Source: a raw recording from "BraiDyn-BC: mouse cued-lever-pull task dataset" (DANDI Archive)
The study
The collection links wide-field calcium imaging of mouse neocortex to behaviour. Over 15 training sessions, 25 water-restricted, head-fixed mice learned to pull a lever with the right forelimb within 1 s of a tone and hold it for water.

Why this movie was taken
It is one unselected excerpt of many, so it may be uneventful. Male VG1-GC#63 (VGluT1-Cre::Ai162, 187 days) is awake, training day 10. GCaMP6s in excitatory neurons, seen through intact skull, reports population calcium, not single cells. Olfactory bulbs top, visual cortex bottom, left hemisphere left. Left panel: blue-excited fluorescence, fixed contrast. Right: blue minus violet dF/F (reduces blood-flow signals; some remain on vessels), against each pixel's 25th percentile, -4.6% black to +33.5% white. 199 frames, 0-59.4 s, nine raw frames averaged each (about 0.3 s), blurring fast events. Spatial scale not recorded. Tones (0.2 s): 3.9, 10.2, 25.1 (pull too short, no water), 38.6, 45.0, 53.5 s. Water: 4.3, 10.5, 39.2, 45.3, 54.0 s. Main pulls outside trials: 14.9-15.8, 16.9-19.2, 19.8-20.6, 28.1-31.1 s. Licks mostly accompany trials, also near 15, 29 and 58.5 s. Load-sensor movement is highest at 30-32 s.

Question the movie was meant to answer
How, where and when does dorsal cortex activity change, if at all, around tones, pulls, licking, water and other movement?

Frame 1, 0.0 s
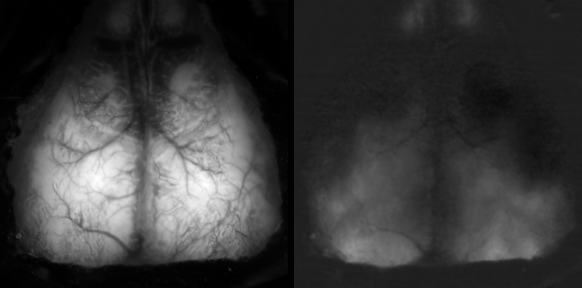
Excitatory neurons across both cortical hemispheres are being read as a population. Their spikes let calcium in, GCaMP6s binds it and brightens, and each patch sums many cell bodies and their neuropil, rising in fractions of a second and fading more slowly. Raw fluorescence shows the preparation: paired hemispheres, the midline sinus, branching surface vessels that absorb light, and the olfactory bulbs in front. Motor areas lie frontally, somatosensory areas behind and lateral to them, and retrosplenial and visual areas at the back. In trained mice, these regions exchange signals through thalamic and corticocortical loops, so a tone, forelimb pull, lick or reward could engage them in sequence. The experiment asks which areas change, and when.

Now, by the listed times almost 4 s before the first tone, the cortex is unevenly active. Occipital, probably visual, cortex on both sides and adjacent posterolateral cortex stand about 10% above their own low-activity reference, as do the bulbs more weakly. Frontal and anterolateral cortex sit near or below it, lowest on the right, and medial retrosplenial cortex is only modestly raised. This could be spontaneous activity, arousal, or the tail of an event that began before the clip. The sharp edge along the left posterior vessel suggests some residual blood-flow signal there.

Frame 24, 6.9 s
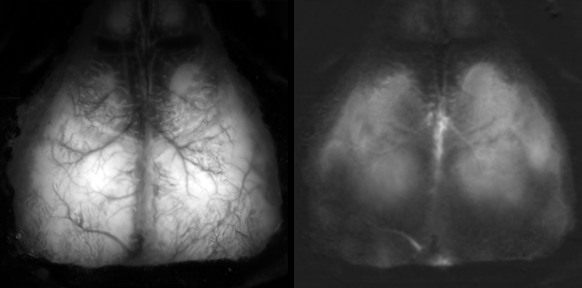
Cortical excitatory activity comes in brief bilateral episodes that do not follow the tones and water at their listed times. The occipital activity seen at the start is gone by 1.2 s. From 3.3 s frontal motor and more posterior, probably limb and trunk somatosensory, cortex rise on both sides, reaching about 9-13% at 3.9 s. The rise begins before the listed 3.9 s tone and decays through the listed pull and licking, the olfactory bulbs peaking slightly later; by 5.7 s most cortex is at or below reference. From 6.3 s, with nothing listed, a stronger episode fills the same areas while visual cortex stays low.

Such activity elsewhere accompanies movement of any kind, most strongly in motor and somatosensory cortex (PMC8324299), and in this mouse's other sessions it rises within about 0.5 s of pulls. Here the log fits the imaging poorly as listed, but well if moved about 22 s earlier, so the two are probably out of register. The short pull of the failed trial would then drive the first episode and the long pull listed at 28.1-31.1 s the second. Sinus and left posterior vessel brighten with both, probably through blood-volume change.

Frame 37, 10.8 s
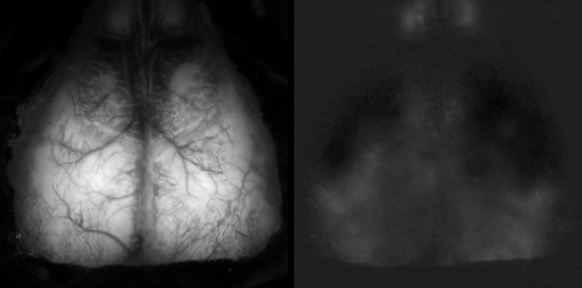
The frontal and somatosensory episode ends from front to back, so it is not one uniform rise and decay. Frontal motor cortex falls toward reference by 8.1 s, while probable limb and trunk somatosensory cortex stays at about 15% on both sides until 9.0 s and peaks near 20% on the left at 9.6 s. A posterolateral band, perhaps association or auditory cortex, emerges by 8.1 s and is clearest at 9.3-10.2 s. The olfactory bulbs strengthen over the same seconds, perhaps with sniffing. If the behaviour log is moved about 22 s earlier, the long pull spans 6.1-9.1 s and the strongest body movement 8-10 s: frontal activity then marks the start of the pull, limb cortex stays engaged while the lever is held, and the posterolateral band strengthens around release.

Between 9.9 and 10.8 s the remaining activity drops, and frontal and anterolateral cortex fall below reference while the bulbs stay raised. Left limb cortex stays a few percent above right throughout this decline, as right-forelimb use could produce, but the difference is small. The tone and water listed at 10.2 and 10.5 s probably belong to another moment, so the fall should not be read as a reward response.

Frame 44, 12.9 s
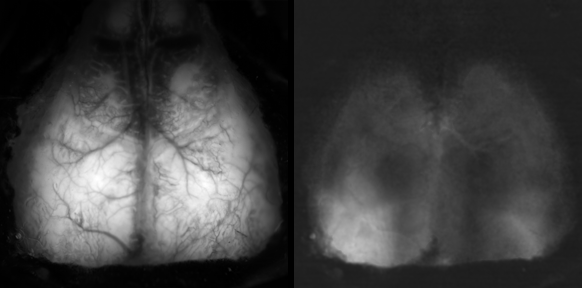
Visual cortex switches on abruptly in both hemispheres after a quiet spell. Up to 12.6 s the low state lifts unevenly: the olfactory bulbs fade between 11.1 and 12.0 s, and frontal cortex returns to about reference, whereas right parietal and then right occipital cortex stay low. Left occipital cortex is already slightly raised at 12.0-12.3 s, and a small left lateral patch, perhaps whisker cortex, strengthens by 12.6 s.

Within one frame, occipital and adjacent posterolateral populations then rise, to about 20% on the left and half that on the right, with a weaker rise across frontal cortex. Such a fast, widespread onset suggests synchronous firing and rapid GCaMP6s loading. At listed times the rewarded pull ended only 0.4 s earlier, at 12.5 s; on the log moved about 22 s earlier, the mouse was still through the quiet spell and made one very brief pull at about 12.8 s. In this mouse's other sessions similar occipital bursts accompany some brief pulls outside trials, so a quick movement, an eye movement or the visual input it brings is a plausible trigger. The brain barely shifts in plane, so motion poorly explains the rise.

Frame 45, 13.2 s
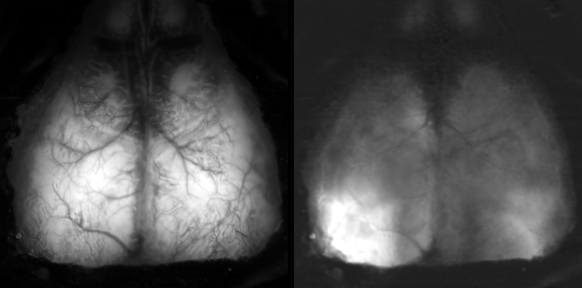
Visual cortex keeps recruiting excitatory neurons, so the occipital event is building rather than flashing and fading. Left occipital and adjacent posterolateral populations climb beyond the display range in places (over 33%), so their peak is hidden, while their right counterparts reach only about 15-20%. The left focus brightens in place and keeps a sharp medial border instead of spreading evenly, as expected if firing is strongest within particular visual areas and GCaMP6s is still accumulating calcium. Stronger drive from the right visual field could explain the asymmetry, but so could spontaneous activity.

Activity also broadens: the low probable limb-somatosensory patches fill in on both sides, the olfactory bulbs rise, and the left medial frontal and retrosplenial strips strengthen. In mice, medial frontal and retrosplenial cortex connect with visual cortex, so a shared network or arousal change is plausible. Several vessels now stand dark within brighter tissue, which favours a parenchymal calcium rise over motion.

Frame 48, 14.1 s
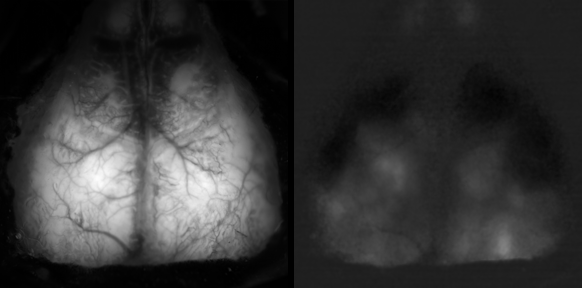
The visual event collapses almost as quickly as it arose, and cortex breaks up into small active islands. Left occipital populations lose about a third of their signal by 13.5 s and are only slightly above reference now. The signal halves in roughly half a second, close to the 0.4-0.65 s half-decay reported for GCaMP6s in transgenic mice (PMC4177405), so excitatory firing probably stopped almost at once after the peak. The olfactory bulbs strengthen while visual cortex fades, and drop only after 13.8 s, so the two are not simply one shared signal.

Frontal and anterolateral cortex sink below reference on both sides from 13.8 s. A left, probably limb somatosensory, focus fades more slowly than its surroundings and stands out at about 8%, with a fainter right counterpart. A compact right occipital focus is newly active at 14.1 s, so visual activity now favours the opposite hemisphere. With the behaviour log moved about 22 s earlier to match the imaging, no pull falls here and the load sensor becomes almost still after 14 s, so these islands probably do not need overt movement.

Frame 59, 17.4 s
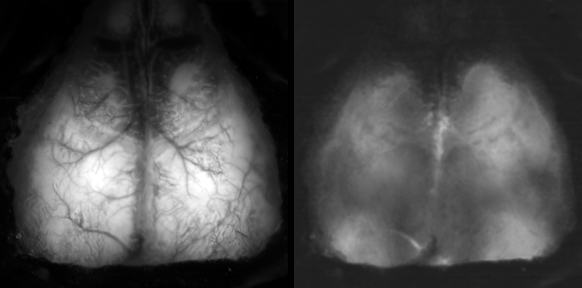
Cortex moves from near-silence to broad activation in a staged order. The right occipital focus peaks at 14.4 s and fades by about 15.6 s, while most other excitatory populations stay near or below reference and the left limb-somatosensory focus dims. Faint left frontal and lateral patches appear at 15.3 s and stand out by 16.2 s, while left occipital cortex dips; they may be linked motor and somatosensory areas serving the forelimb, whiskers or mouth. At 16.8 s medial frontal, retrosplenial and lateral cortex rise on both sides, and from 17.1 s frontal, somatosensory and occipital populations are strongly active bilaterally.

At listed times a pull at 14.9-15.8 s met near-silence and a second from 16.9 s met this rise. Moved about 22 s earlier to match the imaging, the log instead has the mouse still until a tone at 16.6 s, a rewarded pull from about 17.0 s and water at 17.2 s. The medial and retrosplenial rise would then follow the tone and lead the pull, and the broad rise would accompany the pull, as expected for cue or preparation followed by movement. The order rests on single frames. Bright sinus and vessel outlines suggest a blood-volume change adds to it.

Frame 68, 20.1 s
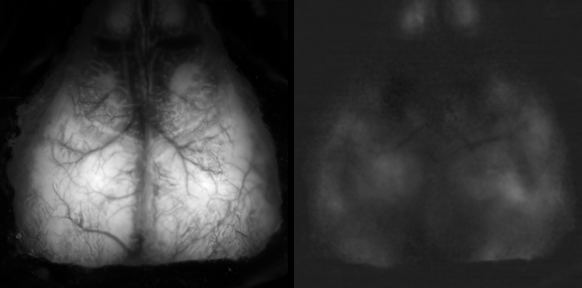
Excitatory activity narrows to a sensorimotor pattern during the pull, then shuts down about a second after release. Occipital populations decline from 17.4 s and are low by 18.9 s. Frontal motor cortex declines gradually alongside them, the left ahead of the right, while probable limb and trunk somatosensory cortex stays at about 14-18% on both sides until 19.2 s. Motor output at the start of the pull and limb feedback while the lever is held could produce this sequence; its symmetry fits posture or whole-body movement added to right-forelimb use. The pull ends at 19.2 s both at its listed time and after moving the log about 22 s earlier to match the imaging, where it is a rewarded trial with strong body movement at 18-20 s. A lateral patch, perhaps whisker cortex, stays low on each side.

After release, limb cortex falls from 14% at 19.2 s to 2% by 20.4 s, the bulbs brighten, and a posterolateral band emerges, strongest on the right at 19.5-20.1 s. The sensorimotor order matches that of 6.9-10.2 s: frontal cortex falls first, limb cortex outlasts it, and the posterolateral band strengthens last.

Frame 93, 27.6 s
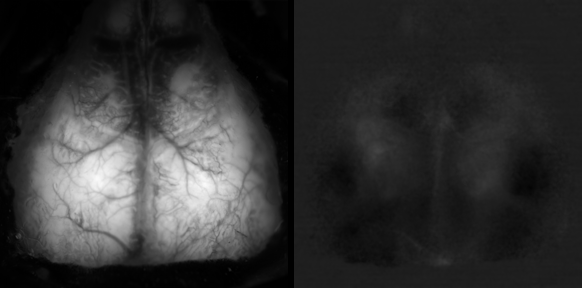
The cortex replays its front-to-back sequence. After near-silence at 20.7-22.5 s, broken only by paired lateral patches at 21.9 s of which the left lasts longer, frontal motor and probable limb and trunk somatosensory populations rise from 22.8 s and peak near 23.7 s on both sides. This is about 2 s before the listed 25.1 s tone, and the load sensor at listed times is almost still. On the log moved about 22 s earlier to match the imaging, the near-silence is the still period, a tone and rewarded pull begin at about 23.0-23.1 s, and the lever is held to 25.1 s with licking and body movement. The rise then fits a trial-evoked movement response.

Frontal activity wanes from 24.0 s while limb cortex holds. Occipital and posterolateral cortex stay at 1-3% until 24.9 s, then jump at 25.2 s, first on the left, as the lever is released and briefly pulled again. By 26.4 s frontal cortex is low while somatosensory, posterolateral and occipital cortex and the bulbs remain active; by 27.6 s visual and lateral, perhaps whisker, areas sit below reference.

The sinus is bright during the frontal phase and dark at 26.4 s, so blood-flow residue may shape part of the sequence.

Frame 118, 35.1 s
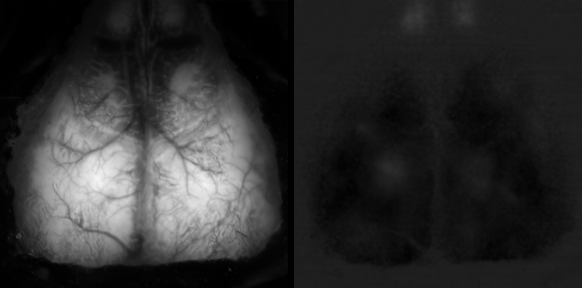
The cortex passes through several distinct patterns rather than one sustained response. At 27.9-28.8 s probable limb and trunk somatosensory cortex and the posterolateral band are active on both sides with the bulbs raised, while frontal cortex rises only briefly. By 29.4-30.0 s most cortex is at or below reference. At 30.3-30.9 s four discrete islands stand out, paired frontal motor and paired anterolateral, perhaps whisker or mouth, foci at about 6-13%, over strongly reduced visual cortex; they fade by 31.2-31.5 s as the somatosensory cortex between them falls to its lowest.

From 31.8 s a broad frontal-somatosensory episode builds, joined briefly by occipital cortex at 32.1 s and peaking at 32.4-32.7 s. Frontal cortex declines through 33.3 s, limb cortex holds until about 34.2 s, and by 35.1 s only a left, probably limb, focus and the bulbs remain.

At listed times this is a long pull with maximal body movement during near-silence, which is hard to explain. Moved about 22 s earlier to match the imaging, the log gives a brief pull at 27.7 s, stillness at 30-32 s with a tone at 31.5 s, and a rewarded pull at 31.7-33.7 s. The islands then precede the trial, perhaps as whisking or anticipation, and the broad episode accompanies it.

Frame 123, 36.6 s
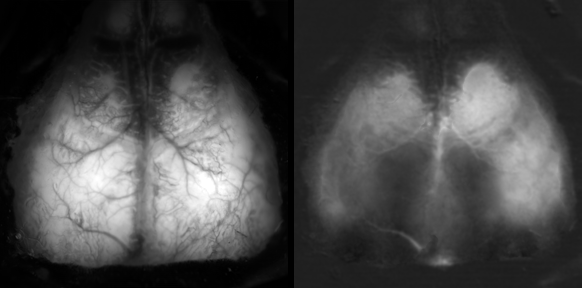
Excitatory populations go from near-silence to a strong frontal and lateral episode within one frame, so this onset is abrupt where the previous decline was gradual. The bulbs and the left limb focus fade, and by 36.0 s most cortex is at or below reference, with visual cortex lowest. At 36.3 s frontal motor and lateral, probably whisker and mouth somatosensory, cortex switch on bilaterally, more strongly on the right, and they climb to about 16% left and 22% right frontally by 36.6 s.

Limb and trunk somatosensory cortex between them stays comparatively low, as does visual cortex. That is nearly the reverse of 32.7 s and closer to the islands of 30.3-30.9 s, so frontal cortex can pair with different sensory areas. No pull is listed here and the load sensor is almost still at listed times. With the log moved about 22 s earlier to match the imaging, a short pull outside a trial falls at 36.3-36.9 s with licks from 36.5 s, so a quick pull plus mouth movement could drive this pattern; whisking is not recorded.

The sinus and left posterior vessel brighten clearly only at 36.6 s, after cortex, so vessel residue is unlikely to have started this rise.

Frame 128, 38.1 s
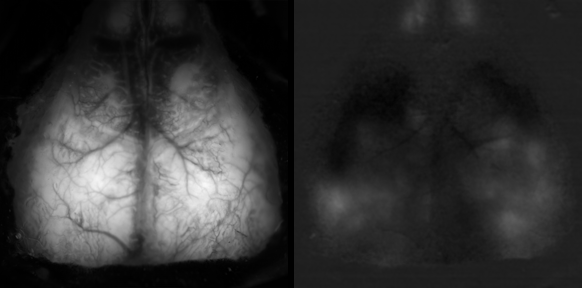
The cortex runs its front-to-back sequence again, faster and lopsided, after the abrupt frontal-lateral episode. Frontal motor populations weaken from 36.9 s, the left ahead of the right, while probable limb and trunk somatosensory cortex, spared at the peak, fills in modestly by 37.2-37.5 s. A small right lateral focus, perhaps whisker or mouth cortex, outlasts its surroundings. By 37.8 s activity has shifted to posterolateral patches on both sides, reaching right occipital cortex, and the bulbs have risen, perhaps with sniffing. This order now follows a frontal-lateral onset too, so the late stage does not depend on which sensory areas were recruited first.

By 38.1 s frontal and anterolateral cortex lie below reference, deepest on the left. The log moved about 22 s earlier to match the imaging ends at about 37.4 s, just after the brief pull and licks, so the late stage has no behavioural record and the tone listed at 38.6 s probably does not belong here. The sinus flash is gone by 37.2 s while cortex is still active. The brain shows almost no in-plane shift, so a rapid change in blood volume is likelier than sliding tissue.

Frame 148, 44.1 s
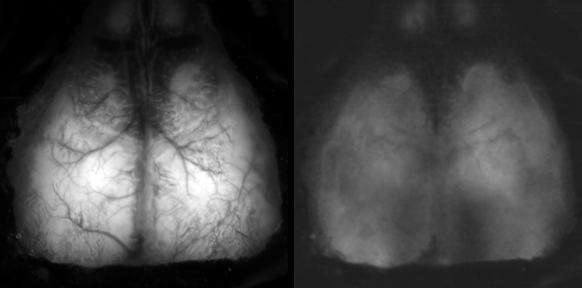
Cortex stays near-silent for about two seconds, then reactivates from front to back. Frontal and lateral populations are lowest at 38.4-38.7 s, in places at the display floor, and the low state persists at 40.2 s. A tone and water are listed at 38.6 and 39.2 s, but matching log to imaging moves the log about 22 s earlier and leaves no behavioural record here, so whether the mouse was still or in a trial is unknown.

From 40.5 s frontal and probable limb and trunk somatosensory cortex rise on both sides, peaking at about 41.1 s. The sinus and left posterior vessel brighten at the onset, as in earlier episodes that fit pulls, so an unrecorded movement is likely and blood-volume change probably contributes at first; the sinus has faded by 41.1 s while tissue signal continues. Frontal cortex then falls, and at 42.0 s occipital cortex, stronger on the left at 21%, and the bulbs are active, so this front-to-back sequence also ends in visual areas.

At 43.2 s little but paired parietal foci remains, the right stronger, with a weak left occipital trace. From 43.8 s activity rises broadly, and by 44.1 s nearly all cortex is active except right medial visual cortex.

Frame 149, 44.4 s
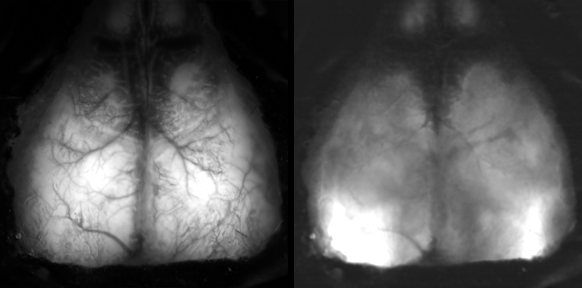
Visual cortex ignites in both hemispheres within one frame, repeating the occipital event of 12.9-13.2 s but more strongly and more symmetrically. Left occipital and posterolateral populations exceed the display range over a wide area, so their true peak is hidden, while the right hemisphere shows a narrower, lateral focus that also exceeds the range at its centre. The larger left area recurs, which suggests that a particular visual network is recruited, with synchronous firing quickly loading GCaMP6s. Visual input, an eye movement, a quick body movement or spontaneous thalamocortical activity could trigger it; none is recorded reliably here.

The event grows out of the broad rise at 44.1 s, when left occipital cortex was already raised. Lateral, perhaps whisker, cortex more than doubles on both sides, to about 20%, and limb cortex reaches about 19%; left medial frontal and retrosplenial cortex strengthen and frontal cortex changes least. The left posterior vessel now crosses the active tissue as a dark line, favouring a parenchymal calcium rise over blood flow. The listed tone is still about 0.6 s away, and the log probably does not match the imaging, so sound and reward are not implicated.

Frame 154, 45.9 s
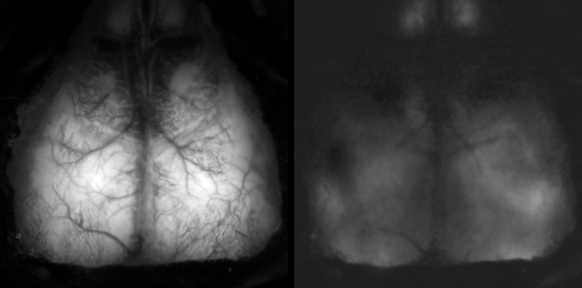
The visual event fades over more than a second while activity moves to lateral and parietal cortex, then most of the cortex declines together. Left occipital cortex drops below the display ceiling by 44.7 s but is still about 22% at 45.0 s and 15% at 45.6 s, so firing probably continues after the peak, unlike the quicker fall after 13.2 s. Right lateral, perhaps whisker, cortex climbs to about 27% at 45.0 s, right posterolateral cortex stays near 30%, and probable limb and trunk somatosensory cortex peaks at 21-22% on both sides.

Frontal cortex wanes from 45.0 s and sinks to about reference by 45.9 s, with left lateral cortex close behind. Parietal populations and the right posterolateral band fade later, and the bulbs stay raised, so the front-to-back order recurs. A tone and pull are listed at 45.0-45.1 s, but the log fits the imaging only when moved about 22 s earlier and then has no entry here, so this decline should not be tied to tone or reward. No left forelimb focus appears. The frontal midline vessels flash only at 45.0 s, in raw fluorescence too; the brain barely shifts in plane, so a transient blood-volume change is likelier than motion.

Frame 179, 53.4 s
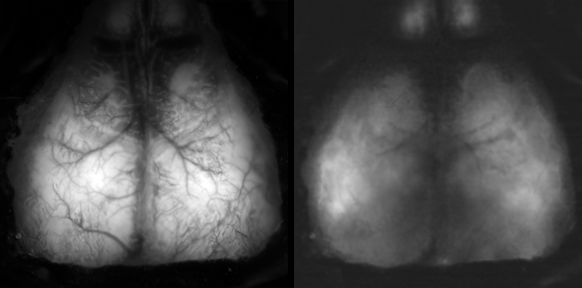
The cortex goes nearly silent, reactivates from medial and frontal areas, then recruits a lateral network. From 46.8 to 48.3 s most excitatory populations lie at or below reference, with left limb somatosensory cortex lowest, near the display floor, at 48.0-48.9 s. At 48.6-49.2 s retrosplenial, medial frontal and right lateral cortex rise while limb cortex stays suppressed, a staging like that of 16.8 s.

By 49.8 s frontal motor and lateral cortex are strongly active on both sides, frontal signal reaching about 14% left and 21% right; the vessel brightening at 49.5 s suggests some blood-volume signal. Limb cortex follows at 50.1-50.4 s. Frontal signal is low by 51.0 s as the bulbs rise, but paired limb and trunk somatosensory populations strengthen again to about 19% by 52.5-52.8 s, so they receive renewed drive.

Lateral, probably whisker, and posterolateral populations climb from 52.5 s, and by 53.4 s the left lateral cortex is at 24% while limb cortex has weakened and frontal cortex has refilled. This rise starts about 1 s before the tone listed at 53.5 s, so that tone did not start it. The log probably runs about 22 s late against the imaging and covers none of this interval, so movement or whisking can only be guessed.

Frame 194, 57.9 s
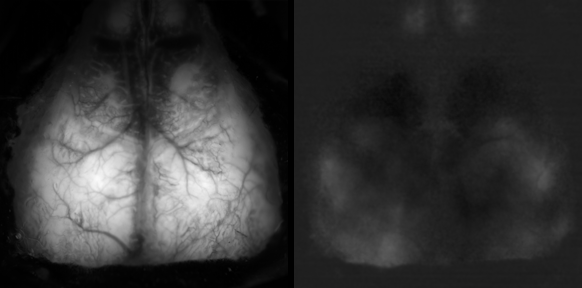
The lateral network takes over and stays active for about three seconds. Lateral, probably whisker and mouth somatosensory, populations strengthen on both sides, the left beyond the display range at 54.0-54.6 s and the right peaking at 54.6 s with about 32%. Activity already under way at 53.4 s feeds this rise. Tone, pull, water and licking are listed at 53.5-55.7 s, but the log fits the imaging only when moved about 22 s earlier, so drinking cannot be assigned to it; whisking or mouth movement remains plausible from the area alone.

Medial parietal, probably limb and trunk, cortex declines steadily from 53.1 s and is low by 55.5 s, while frontal, lateral and occipital populations fade slowly until 57.0 s, the right staying stronger. GCaMP6s unloading alone poorly explains signal lasting this long, so firing probably continues. Losing parietal cortex first breaks the front-to-back order. The bulbs dim by 55.8 s, and only partly recover.

Frontal cortex then drops below reference by 57.9 s, leaving weak lateral patches and a small left medial occipital focus.

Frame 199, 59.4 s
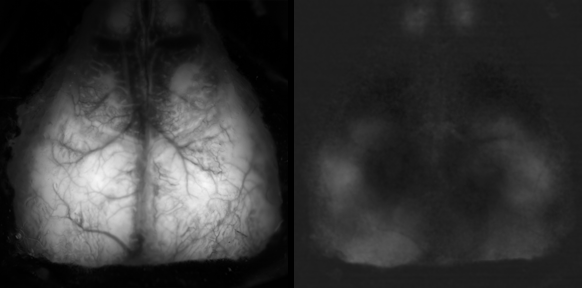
The lateral-frontal network fires once more. Lateral, probably whisker and mouth somatosensory, populations and left occipital cortex strengthen first, at 58.2 s, while frontal cortex only returns to reference. Frontal motor cortex joins on both sides by 58.5 s, and a compact left lateral focus peaks at about 19% at 58.8 s. Medial parietal, probably limb and trunk, cortex stays low throughout, which fits orofacial rather than limb or postural engagement. A lever pull and licks are listed at 58.3-58.9 s and would overlap this episode, but the log fits the imaging far better when moved about 22 s earlier, so the match may be chance; low limb cortex during a pull would also be unlike this mouse's other pulls.

Frontal populations then drop to just below reference by 59.4 s, leaving lateral cortex and a broader, sharply bordered left occipital area, probably visual. The bulbs barely change, so they are not tied to this episode. The midline vessels flash only at 58.2 s while the tissue signal continues; with no measurable brain shift, a brief blood-volume change is likelier than motion.

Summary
Excitatory cortical neurons fire in populations linked by thalamic and corticocortical loops. Calcium enters as they spike, and GCaMP6s reports the summed result. Over 59.4 s this cortex alternated between near-silence (21.3-22.5, 36.0, 38.7-40.2, 46.8-48.3 s) and mostly bilateral episodes lasting about one to several seconds. The commonest episode engaged frontal motor and probable limb and trunk somatosensory cortex; frontal cortex faded first, limb cortex lasted, and parietal, posterolateral or occipital areas and the olfactory bulbs often came last (6.3-10.2, 17.1-20.1, 22.8-26.4, 31.8-35.1, 40.5-42.0 s). A second pattern paired frontal with lateral, probably whisker and mouth, cortex while medial parietal cortex stayed comparatively low (30.3-30.9, 36.3-36.6, 54.9-57.0, 58.5 s). A third was an abrupt occipital burst covering more of the left hemisphere (12.9-13.2, 44.4 s). The sinus and a left posterior vessel flash at the start of many episodes without measurable in-plane brain shift, so blood volume probably contributes there.

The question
Where and when activity changes is clear, but the behaviour log and imaging are probably out of register by about 22 s. At listed times cortical activity is unrelated to pulls and body movement (r about -0.1 for pulls and -0.2 for movement at the usual 0.3 s lag). Moving the log 21.7 s earlier gives r 0.75 for pulls and 0.63 for movement, whereas five other recordings, two from this mouse, match best at about zero offset by pulls. The cause of the offset is unknown. On the corrected clock, stillness goes with low activity; frontal and limb cortex rise with pulls in one failed trial (3.1 s), three rewarded trials (16.6, 23.0, 31.5 s) and a long pull outside trials (6.1-9.1 s); limb cortex stays active while the lever is held. Retrosplenial and medial frontal cortex rose between one tone and its pull (16.8 s). Water and licking overlap movement and cannot be separated from it. No strongly left-sided forelimb response appeared. After 37.4 s there is no matching behaviour, so the later episodes cannot be assigned. Conclusions drawn from the listed times, such as low frontal activity after water, should not be relied on.

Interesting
1. The 22 s mismatch decides how the whole clip is read. I am confident the listed times do not fit, and fairly confident of the size of the offset. Checking frame triggers against the lever record for the whole session, and whether the offset is constant, would test it.

2. Occipital and posterolateral populations burst at 13.2 and 44.4 s, halving within about 0.5 s the first time and about 1.2 s the second. The first falls with a brief pull on the corrected clock, and this mouse's other sessions show such bursts near some brief pulls, though not all. Visual drive, an eye movement or a quick body movement could cause them. Epileptiform events of some GCaMP6 lines are brief, nearly always symmetric and usually weaker or rarer in visual cortex (PMC5604087), so they fit poorly but are not excluded. Eye video, recording in darkness and cortical field potentials would test it.

3. Frontal cortex paired with limb and trunk cortex during held pulls, or with lateral cortex at 36.6 s, when the corrected log has a brief pull with licking, and at 54.9-57.0 s, when behaviour is unknown. This may separate limb from orofacial engagement. I am moderately confident the patterns differ, less so of the area identities. Face and body video, atlas registration and whisker and paw stimulation would test it.

